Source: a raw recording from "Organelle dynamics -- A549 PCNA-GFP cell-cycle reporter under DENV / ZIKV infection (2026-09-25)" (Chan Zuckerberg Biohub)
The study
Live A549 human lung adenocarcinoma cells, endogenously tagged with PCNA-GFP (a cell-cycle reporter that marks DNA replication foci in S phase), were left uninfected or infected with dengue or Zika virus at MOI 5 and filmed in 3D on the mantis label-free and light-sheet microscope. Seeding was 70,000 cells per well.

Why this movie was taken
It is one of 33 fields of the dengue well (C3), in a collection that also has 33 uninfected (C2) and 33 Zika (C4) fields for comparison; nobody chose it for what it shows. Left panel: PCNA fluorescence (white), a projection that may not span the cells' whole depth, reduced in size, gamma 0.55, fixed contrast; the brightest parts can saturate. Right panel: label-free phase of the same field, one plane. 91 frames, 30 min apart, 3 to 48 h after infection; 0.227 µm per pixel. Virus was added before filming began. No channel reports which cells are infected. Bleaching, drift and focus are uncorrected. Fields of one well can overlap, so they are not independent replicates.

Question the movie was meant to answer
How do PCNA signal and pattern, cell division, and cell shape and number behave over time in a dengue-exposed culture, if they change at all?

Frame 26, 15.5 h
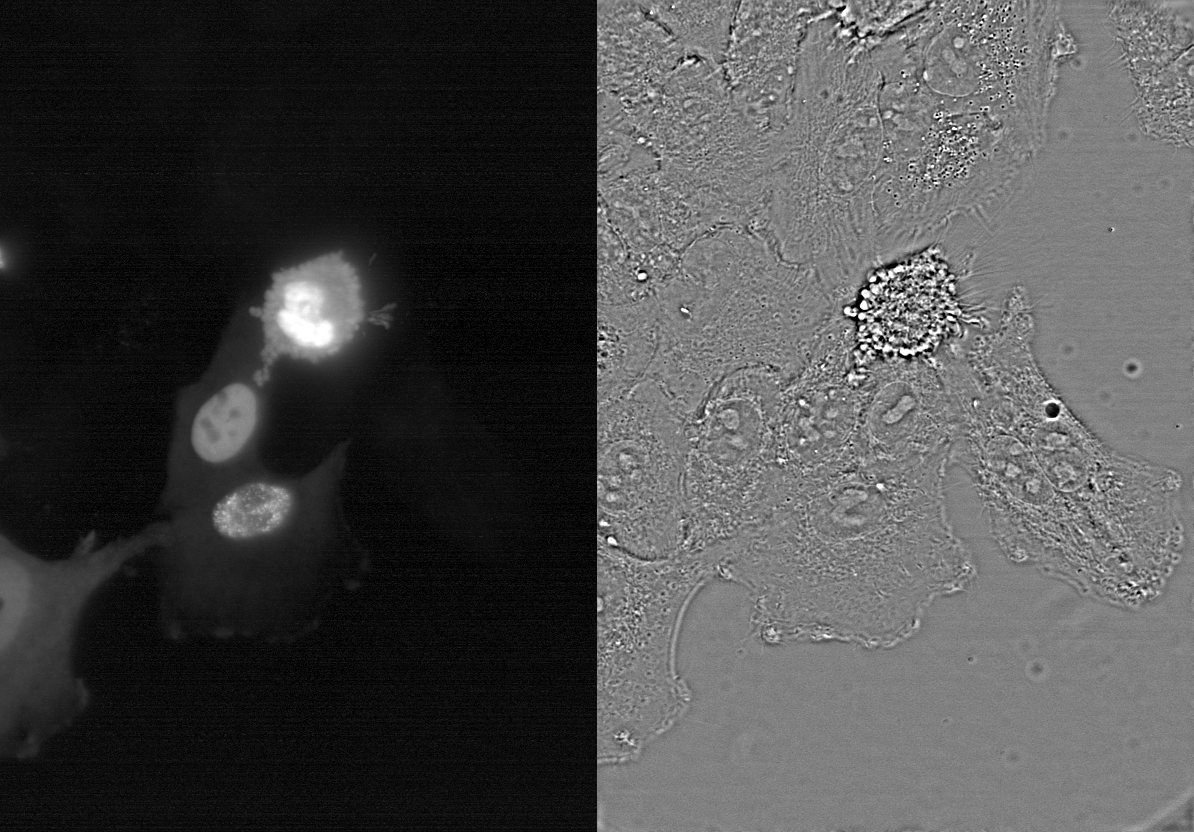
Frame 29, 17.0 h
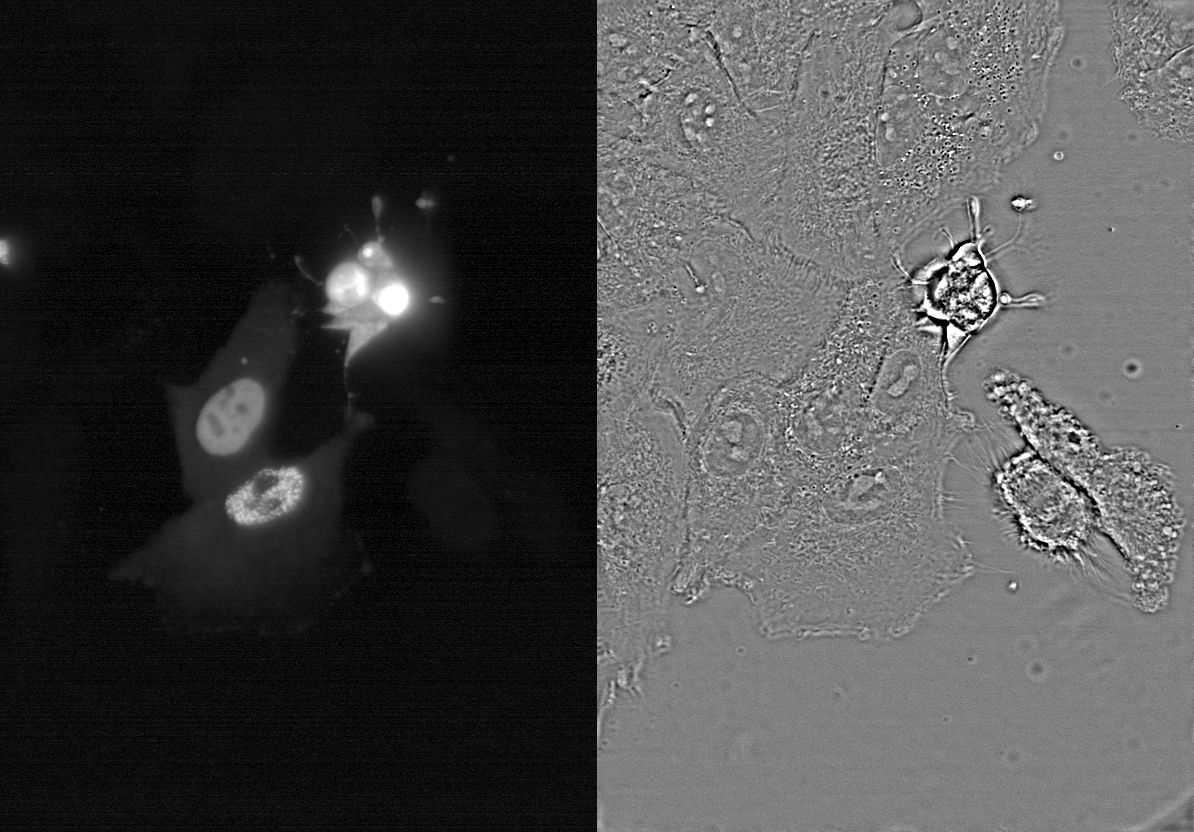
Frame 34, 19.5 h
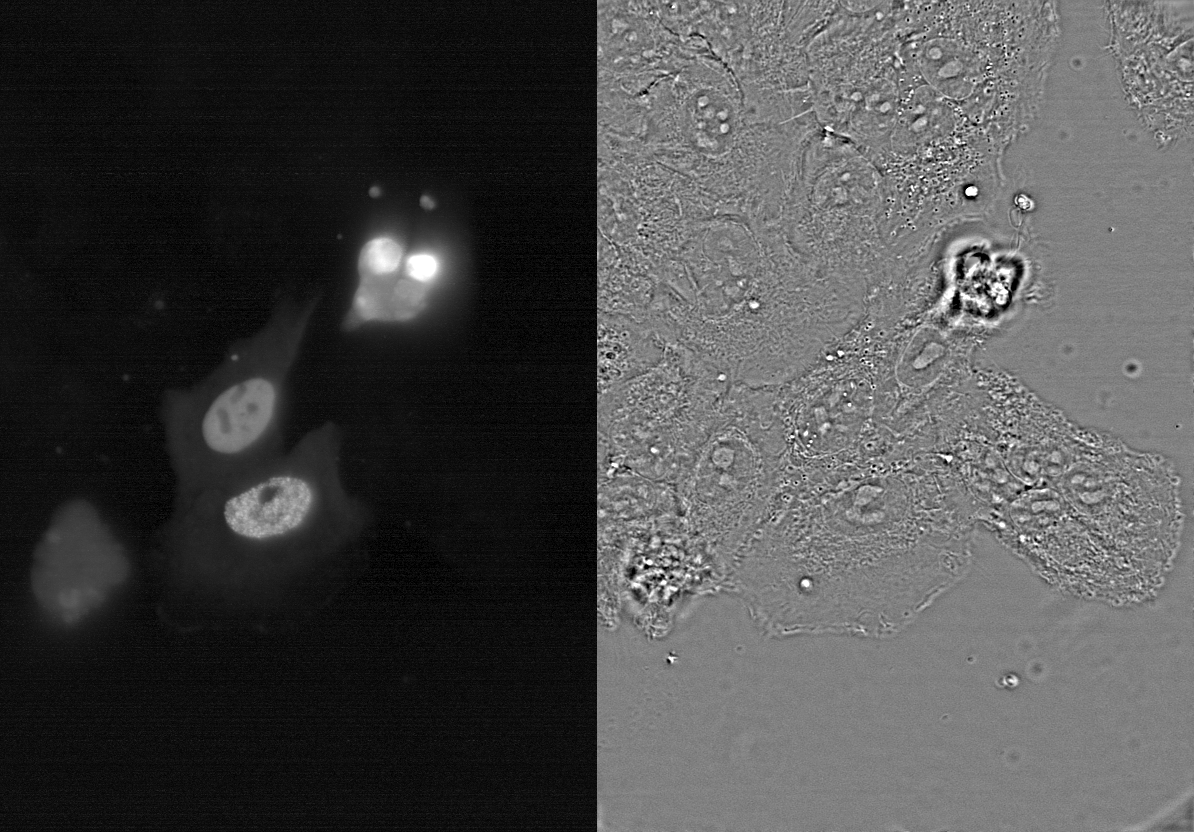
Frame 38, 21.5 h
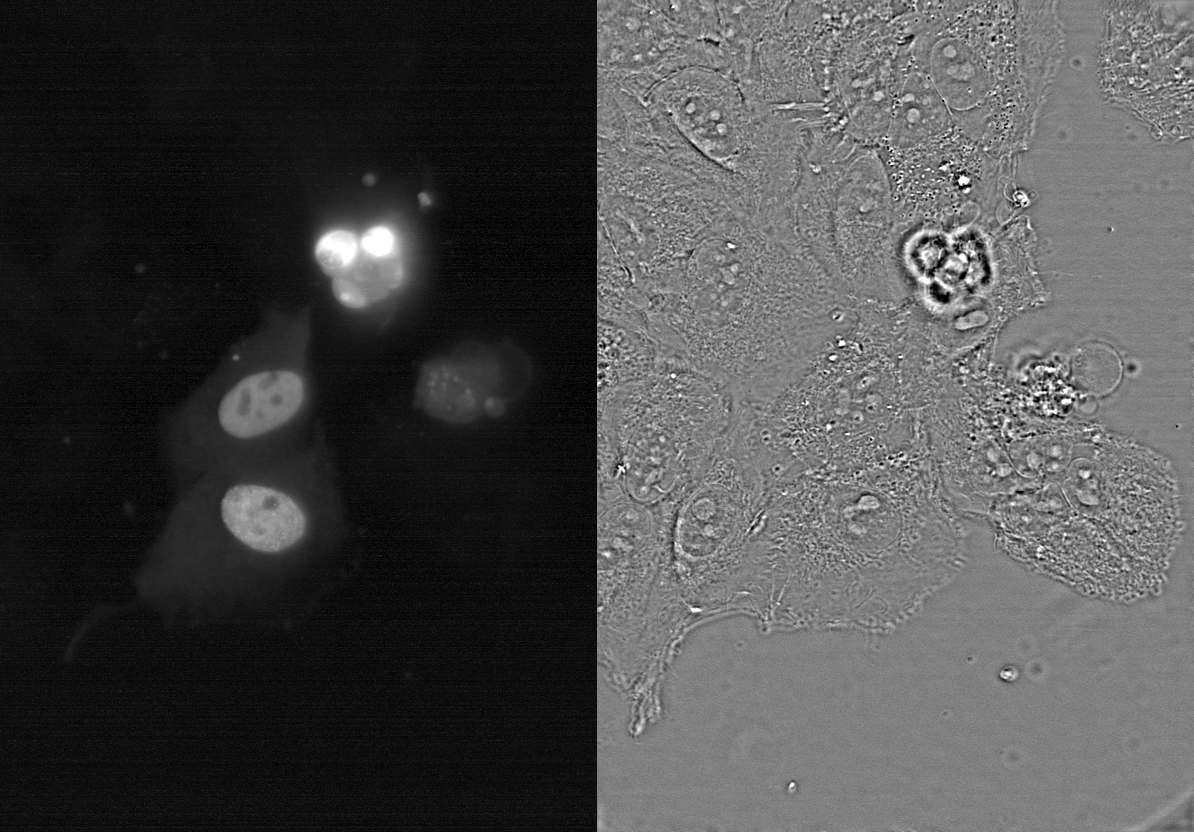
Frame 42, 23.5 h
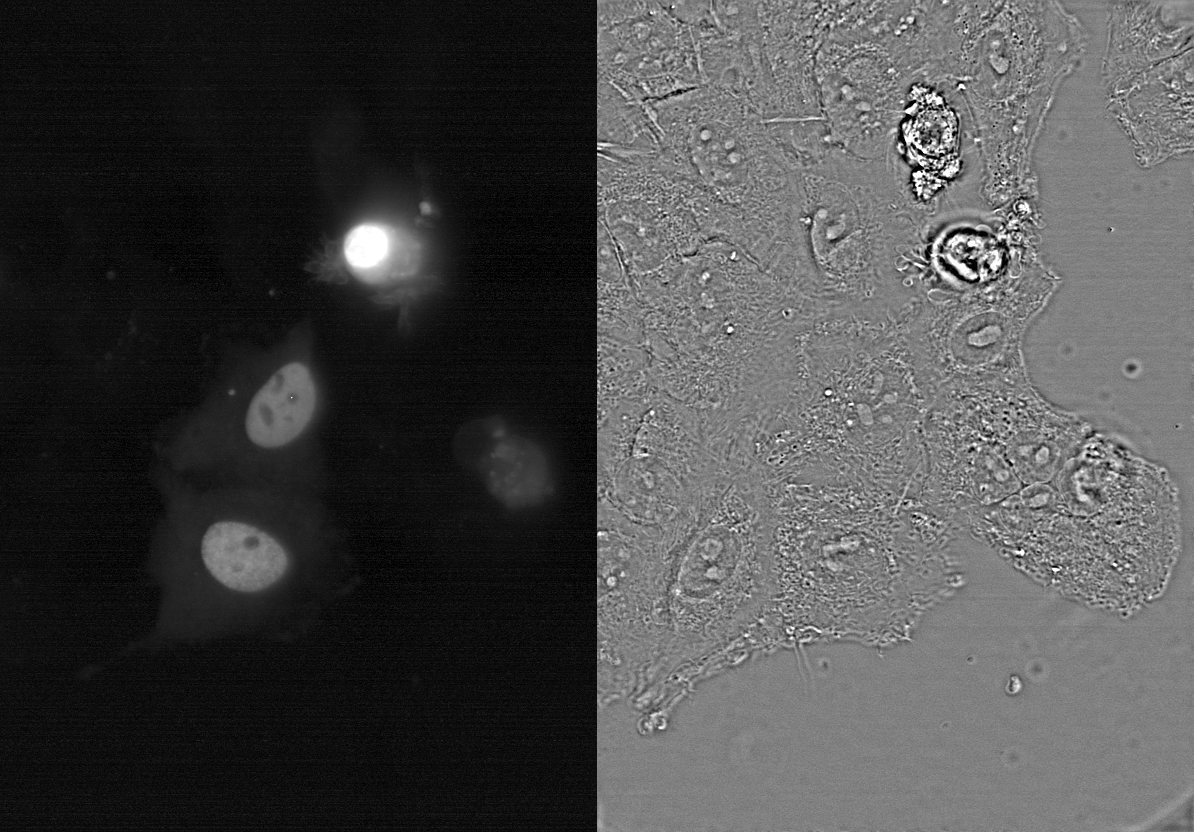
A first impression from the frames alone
S phase starts with strong PCNA foci, which fade within about 5 h into a weak texture lasting a day or more. Seen: the nucleus fills with strong foci at 15.5 to 19.5 h, and these fade by about 20.5 h to a faint fine grain that persists past 40 h. No rim or large late-S clusters and no mitosis follow, while the nucleus enlarges to about 1.7 times its S-entry area. Its own parent instead showed coarse foci and then an abrupt loss to smooth PCNA. Known: fork stress can leave small, diffuse PCNA foci. Inference: replication slowed, stalled or was aborted while growth continued, giving an unbalanced S- or G2-like arrest. Earlier comparison with uninfected fields and with a sister pair in another dengue field makes a one-cell oddity less likely, but infection is unmarked.

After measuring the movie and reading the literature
One dengue-exposed nucleus loses DNA-copying sites early
In a dengue-exposed culture, one lung cell began copying its DNA normally, but within about five hours its bright copying sites almost vanished and it did not divide in the remaining day; one other cell with observed onset faded in much the same way, and none of eight uninfected cells followed from start to finish did.

A normal S phase in this reporter runs in sequence. In uninfected wells PCNA bursts into bright foci at S entry, eases to a fine but distinct pattern, coarsens late, then turns smooth. All eight control S phases followed from entry to exit lasted 13.0 to 16.0 h.

The lower daughter in the main field departs from this. Its parent completed late S and divided by about 8 h. The daughter entered at 15.5 h with an ordinary burst, contrast 0.163. The first part of the fade is normal. But where controls settle at 0.07-0.11 five to seven hours after entry, this nucleus fell to 0.043 and never recovered. No late clusters or mitosis followed and the nucleus grew 1.7-2-fold. Sharp edges, lack of saturation and retained brightness argue against focus, display and bleaching. The projection may miss depth; without z-stacks this cannot be closed, though the same projection showed late foci in the parent.

The day-long weak texture is small, 0.022-0.028 against 0.014-0.021 in smooth controls, with overlapping ranges. Two earlier metrics missed it. It may be uneven chromatin rather than stalled forks.

Repetition is partial. Of five dengue nuclei with observed entry, two faded without a late rise (the target and one in field 0316), one dipped and recovered, one stopped at 10 h after a late-like rise, and one ran about 14 h. The target-like count, 2 of 5 against 0 of 8, is not significant. In field 0211 two of four nuclei lost foci and regained them hours later. Other dengue nuclei completed S and divided, all early in the movie. One bright control also lacked a strong late rise on the metric but divided.

Seen, then, is early or interrupted loss of PCNA foci in some nuclei of a dengue-exposed well. Untested are reduced DNA synthesis, incomplete DNA and infection as the cause; there is one well per condition and no infection marker. Mechanism is open. Translation shutoff is one candidate: dengue represses translation in A549, and translation block slows forks in other cells. PCNA dimming gives it no support, because controls dim too.

The record has no paper. The nearest opened work shows PCNA foci dissolving reversibly after hydroxyurea. What remains new is seeing such loss live in a dengue-exposed culture; searches found no earlier report. EdU, DNA content and viral antigen in the same cells, with z-stacks and replicate wells, would decide it.

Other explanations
1. Projection artefact: the projection may not span the nucleus, so deep late foci could be missed; not excludable without z-stacks. Against: the same projection shows late foci in the target's parent (frame 5), in 0211 and in controls; edges stay sharp; no mitosis in 27 h. In 0316, one nucleus blanked at frames 34-37 while its neighbour kept foci, so not field-wide focus loss. 0.1.
2. Well effect, endogenous replication stress, phototoxicity or aneuploidy: infection is unmarked, one well per condition. For: only 2 of 5 dengue nuclei with observed entry are target-like, and other dengue nuclei completed S. Against: 0 of 8 controls under the same imaging. 0.3.
3. Early death process: sister dies about 36 h, 0211 nuclei die hours after loss. Against: target survives 27 h. May share an upstream cause. 0.15.
4. Bleaching/noise: nuclear signal was 0.34, above G1 0.23, when contrast had fallen; controls enter S with strong foci at 39 h. 0.03 for the fade; more relevant to the weak late grain.
5. Fast complete S then G2 arrest: nuclear enlargement fits; DNA content untested. Against: 5 h against 13-16 h and no late pattern. A better fit for 0316 track 3. 0.1.
6. First reader's small stalled-fork foci: the grain is only about 1.2-1.6x baseline and could be uneven chromatin; cannot be separated.

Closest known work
Nearest opened: PMC11765805 (passages): live PCNA foci dissolve within minutes of hydroxyurea and return after washout. Same optical event, including recovery; differs in being drug-induced, with no virus. PMC7366693 (opened, passages): stress-response translation shutoff or cycloheximide cuts EdU incorporation and fork progress, through histone shortage, in U2OS; no infection experiment in the passages read. PMC5225315 (opened, passages): dengue represses host translation, also in A549, but without eIF2alpha phosphorylation; no PCNA or DNA synthesis in the passages read. Abstract only: PMC9937006 (coronavirus IBV S-phase arrest through polymerase delta), PMC9469085 (parasite-driven S arrest with PCNA staining), PMC3447815 (normal live PCNA patterns), PMC9606669 (Zika and DNA breaks).
Left as new: seeing early or interrupted PCNA foci loss live, cell by cell, in a dengue-exposed culture. Title/abstract searches found no such report; that is weak evidence of absence.

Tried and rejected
AGAINST THE READING: (a) Two SD metrics found no grain above baseline after about 26 h; revised after normalised images and a MAD metric, chosen after the first two failed. The dying sister's grain (0.024) matches the target's late values. (b) Dengue nuclei that completed S: the main parent, two 0211 nuclei and the 0316 upper parent reached late S and divided, all within about 16 h. (c) 0316 track 1 recovered, track 2 was near normal in length, track 3 reached a late-like contrast. (d) After loss, 0316 track 3 grain is at baseline (0.018), so persistent grain is not general. (e) One bright control (0070 track 0, entry unseen) went smooth from a metric value of about 0.08-0.10 with no strong late rise, and other7 track 0 ended from about 0.12; the cells divided, so a missing metric rise alone does not prove arrest. (f) Integrated PCNA falls in the target (1466 to 883) but also in non-dividing controls (1683 to about 1000; 1629 to 1184), so it gives no support for translation shutoff.
EXCLUDED: apoptotic texture in the main sister; edge/dying 0316 track 5. 0211 "entries" at 16.0 and 18.5 h are resumptions. Not opened: Zika and two dengue fields (five-movie limit).

